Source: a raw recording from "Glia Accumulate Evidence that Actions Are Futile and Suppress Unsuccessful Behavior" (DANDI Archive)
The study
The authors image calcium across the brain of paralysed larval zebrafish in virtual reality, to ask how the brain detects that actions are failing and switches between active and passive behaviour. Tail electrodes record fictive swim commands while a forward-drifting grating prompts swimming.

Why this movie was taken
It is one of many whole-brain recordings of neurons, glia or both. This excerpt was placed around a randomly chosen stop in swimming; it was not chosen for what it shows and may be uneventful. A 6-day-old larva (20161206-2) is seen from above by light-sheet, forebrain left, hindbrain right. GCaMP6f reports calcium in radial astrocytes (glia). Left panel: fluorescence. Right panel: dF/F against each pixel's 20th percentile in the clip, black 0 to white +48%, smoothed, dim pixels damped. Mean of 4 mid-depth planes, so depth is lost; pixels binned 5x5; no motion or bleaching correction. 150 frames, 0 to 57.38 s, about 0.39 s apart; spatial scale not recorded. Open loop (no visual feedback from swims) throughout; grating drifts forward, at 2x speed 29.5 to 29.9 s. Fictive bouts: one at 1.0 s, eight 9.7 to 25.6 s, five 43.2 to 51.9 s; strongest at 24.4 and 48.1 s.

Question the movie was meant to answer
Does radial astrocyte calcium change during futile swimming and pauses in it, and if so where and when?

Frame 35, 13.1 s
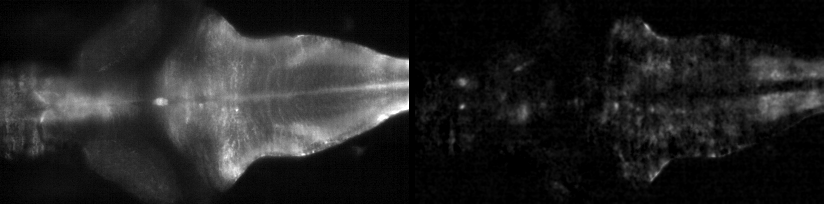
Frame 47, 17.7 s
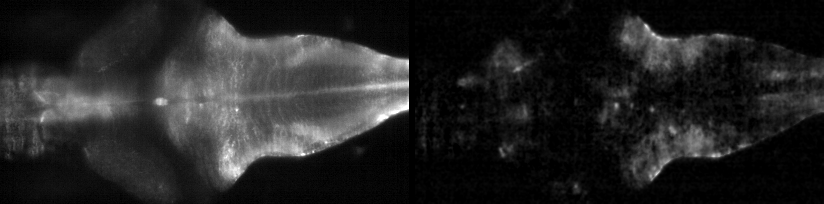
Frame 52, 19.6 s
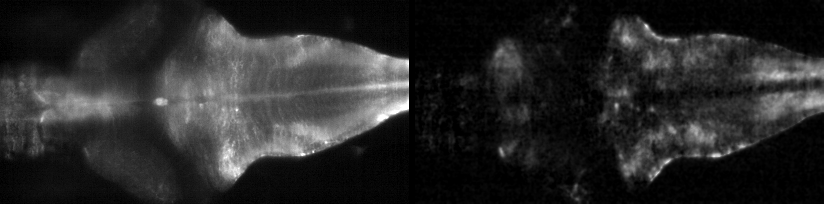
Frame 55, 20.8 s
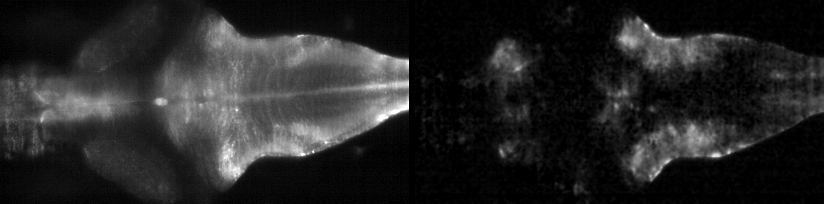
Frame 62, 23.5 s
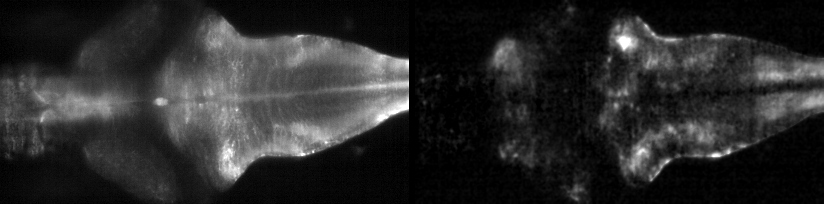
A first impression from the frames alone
Fast glia-reporter pulses, equal in number to bouts, that spare the seam where somata sit. Frames: the columns light on both sides during both swim series (13.1, 19.6, 23.5, 26.2, 46.2, 48.9, 51.2, 52.4 s) and stay silent in the pause. The notes count eight pulses for eight bouts and five for five, with the largest following the strongest bouts, most of a pulse lost within about a second, and a slow tail after each series. The seam stays dark. Established: noradrenergic α1 signalling with store release usually works over seconds. Inference: this is either fast compartmental calcium in glial processes, driven by local motor activity, or neuronal signal from leaky reporter. If glial, each bout would be registered separately from the slow futility integrator.

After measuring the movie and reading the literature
Glia recordings carry a neuron-like swim signal
In four of four fish labelled for glia, the back of the hindbrain flashed during swim attempts in a pattern resembling that of two fish with labelled neurons, so the flashes may be neuronal, although glia closely following nearby neurons would look the same here.

Whether the fast signal comes from neurons or glia was not resolved: no two-colour, cell-resolved or glia-specific test is possible here.

A paralysed larva whose swims have no effect, recorded with a glial label, brightens in two columns beside the caudal hindbrain midline. All 14 peaks fall in the logged swim periods, split 1, 8 and 5 like the bouts, with none in the pauses. Only the two strongest bouts have given times; their pulses begin within a frame of them. In-plane shift is at most 0.1 pixel and brightness gradients explain 1% of the pulse map. Two details fail: the largest pulse follows the strongest bout in one of two series, and the seam is attenuated rather than silent.

The columns belong to a wider pattern. Anterior patches rise too, and lateral bands fall in 12 of 14 pulses. Five of five other movies, three glial and two neuronal, show the columns, although counts equal bouts exactly in only one. In 8 of 8 glia-neuron pairs the swim-period maps agree outside the columns, at r 0.56-0.89, against 0.85 between the neuron fish; in four of four glia fish the match beats all 40 time-shifted controls. For this fish, slow maps and resting brightness are slightly anticorrelated with those of neuron fish. Fast decay is similar, while glia fish keep a larger slow tail.

Three results weaken this. Removing the lateral bands lowers agreement to 0.18-0.67, with the neuron fish at 0.51. Flipping the map front to back still gives 0.37-0.60, because the maps are smooth. The agreement persists in pauses at 0.56-0.77, though changes there are far smaller, so it is not specific to swims.

My best inference, at 0.6, is a modest neuronal component mixed with slow glial calcium, perhaps from reporter expressed in neurons. Glial processes that follow their neighbours predict the same map and remain possible at about 0.3; the weak seam favours them. Axial motion or another fixed artefact, at 0.08, cannot be measured in a four-plane average. That averaging could mix cell types in a pixel, but it would not by itself create 14 separate pulses. There is one excerpt per fish, so the claim covers these six fish only.

The record describes slow glial accumulation and no fast part; the source paper could not be opened. The nearest paper opened, PMC13104814, reports swim-synchronised fast astroglial activity in hypoxia with this reporter. What remains is the resemblance to the neuronal map. Fast swim-locked signals in these glial recordings should not be called glial without a cell-specific test.

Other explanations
1) Fast calcium in glial processes following local neuropil: about 0.3. For: weak seam where radial-glial somata are expected (slope 0.22); diffuse signal; same in 4 of 4 glia fish; preprint reports swim-synchronised fast dynamics in gfap:GCaMP6f astroglia. It predicts the same neuron-like map, so the map cannot exclude it. Against: lateral decreases in 12 of 14 pulses, and decay as fast as neurons, would need unusually fast two-way glial tracking. 
2) Axial motion, optics or another fixed common mode: about 0.08. For: the map persists in pauses in all 8 pairs; axial motion is unmeasurable. Against: paralysis; shift at most 0.1 px; gradients explain 1%; same signed map in lines with opposite mean-brightness patterns; column frame-to-frame changes in pauses are about one eighth of those in swims (0.69 against 5.32 in this fish). 
3) Bout-by-bout noradrenergic alpha-1 drive as source of the fast part: about 0.02. Against: sub-second decay and simultaneous decreases; it remains the expected source of the slow part. No drug test here.

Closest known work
NEAREST: PMC13104814 (passages opened): gfap:GCaMP6f whole-brain imaging; fast and slow astroglial parts separated; fast dynamics of all astroglia synchronised with swims in hypoxia; responses suppressed by tricaine and prazosin. Same: reporter, and swim-locked astroglial signal. Left as new here: futility rather than hypoxia, sub-second decay, lateral decreases, and the direct resemblance to the neuronal map; the passages read do not discuss leak. 
PMC12265949 (passages opened): alpha-1-driven glial rise too delayed for the fast motor phase; passages read report no glial pulse per bout. 
PMC6134141 (passages opened): bout-locked medial hindbrain glycinergic stripe in HuC:GCaMP5G neurons; openly neuronal. 
PMC12889612 (passages opened): distributed motor-related neurons and slow astrocyte rise in futility. 
PMC8215280 (passages opened): review of global and microdomain astroglial calcium.

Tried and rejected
Rejected: in-plane motion, repeated frames, whole-field flashes, background leakage, brightness scaling. Rejected: 'silent seam'; 'largest pulse follows strongest bout' as a rule (1 of 2); 'pulses equal bouts' as a rule across movies (1 of 5 others). Narrowed after a recheck: the map match without the negative bands, spatial nulls and pause-only match all weakened my first reading, so I lowered neuronal origin from 0.7 to 0.6. Lateral 'same-frame' decreases narrowed to 12 of 14 by the peak. My reading of the std map that rec_15986363 lacks columns was wrong. First registration script failed and was rerun. Projection: averaging four planes can mix glia and neuropil in one pixel and hide axial motion; it cannot by itself create 14 discrete pulses, which are in the fluorescence and not only the dF/F panel. Clip-based percentile baselines and dim-pixel damping affect only the right panel.

